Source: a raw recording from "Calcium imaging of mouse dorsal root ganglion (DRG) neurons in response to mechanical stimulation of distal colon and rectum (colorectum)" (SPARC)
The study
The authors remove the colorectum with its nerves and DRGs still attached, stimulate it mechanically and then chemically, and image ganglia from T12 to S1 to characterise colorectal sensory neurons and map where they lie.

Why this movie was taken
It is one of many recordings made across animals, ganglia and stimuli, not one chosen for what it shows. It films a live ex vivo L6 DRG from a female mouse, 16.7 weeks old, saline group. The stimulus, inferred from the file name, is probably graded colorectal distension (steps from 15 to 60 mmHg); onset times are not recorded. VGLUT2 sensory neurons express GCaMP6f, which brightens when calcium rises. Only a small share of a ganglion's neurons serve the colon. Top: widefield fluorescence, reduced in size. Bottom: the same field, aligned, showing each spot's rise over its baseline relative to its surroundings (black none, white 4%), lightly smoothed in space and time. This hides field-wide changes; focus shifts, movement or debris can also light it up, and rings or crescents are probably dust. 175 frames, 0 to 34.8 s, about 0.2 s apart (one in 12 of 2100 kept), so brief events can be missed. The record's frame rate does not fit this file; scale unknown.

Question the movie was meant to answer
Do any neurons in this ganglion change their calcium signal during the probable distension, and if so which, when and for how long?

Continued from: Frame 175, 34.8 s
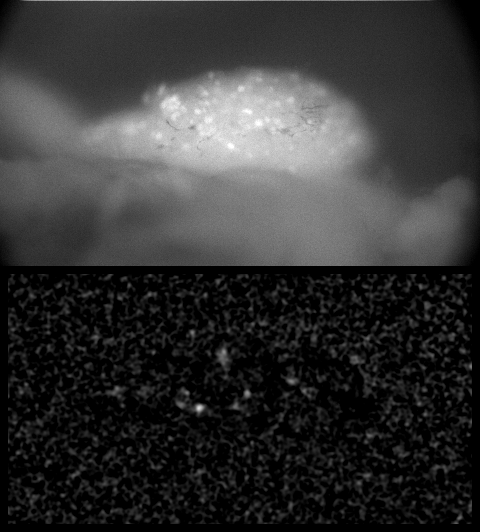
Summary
This L6 ganglion answers four probable distension steps. The whole ganglion shifts slightly toward its crest at 5.0, 11.3, 17.7 and 24.1 s and returns at about 9.5, 16.2, 22.6 and 29.2 s. Each shift is only a twentieth to a sixth of a soma diameter, growing over the first three steps and similar in the fourth. Four holds of about 5 s match this preparation's usual series of 15 to 60 mmHg (PMC6513768).

With that movement removed, about eight compact somata still rise by 2 to 9% during three or all four steps. They rise within about half a second of onset and fall to half within about 0.5 to 1 s of release, unless they have already adapted. Stretch-driven spikes loading the somata with calcium, followed by clearance, explain this best. Their size does not follow the shift, and the brightest resting somata do not change.

Other neurons flicker between steps or hold without them, so spontaneous firing runs alongside. Broad patches may be deeper neurons or focus effects.

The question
Yes, probably. The flank neuron responds at 5 to 8% and the crest neuron at 3 to 9% in all four steps, both mostly held. The cell below the flank neuron (about 4%) and a central one (3 to 4%) also follow all four. The soma beside the bright cluster responds to all four but fades during the holds, fastest in the fourth. Two lower-flank neurons and another central one respond to the first three and weakly or not at all to the fourth. Answering the first, probably lowest, pressure suggests low-threshold afferents.

A branch-edge soma does the opposite, brightening in the first three gaps. The soma below the cluster decays over the first 10 s, then climbs from 24.2 s and stays up to the end, outlasting the last step.

Pressure was not recorded, so step times rest on the ganglion's movement. Focus changes cannot be fully excluded, and field-wide calcium changes are hidden.

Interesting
1. In a flow recording of the same field, where the ganglion hardly moves, the crest soma and the one beside the cluster rise by 4 to 6% at about 4 to 5 s, while the flank soma and its lower neighbour hardly change. The first two may be muscular-mucosal afferents and the others muscular ones. Confidence: moderate. Test: repeat both stimuli with pressure and flow logged, and trace the cells from the colorectum.

2. The branch-edge soma also rises with flow, so its activity between steps may be a mucosal response to fluid draining from the gut. Confidence: low to moderate. Test: vary the emptying rate, or distend with a sealed balloon.

3. The soma below the cluster and a central neuron keep signalling after the last step. This may be after-discharge following strong stretch, or spontaneous firing. Confidence: low. Test: repeat the strongest step alone with a longer recording, and block conduction in the nerve with lidocaine; spikes from the gut should stop while the shifts remain.

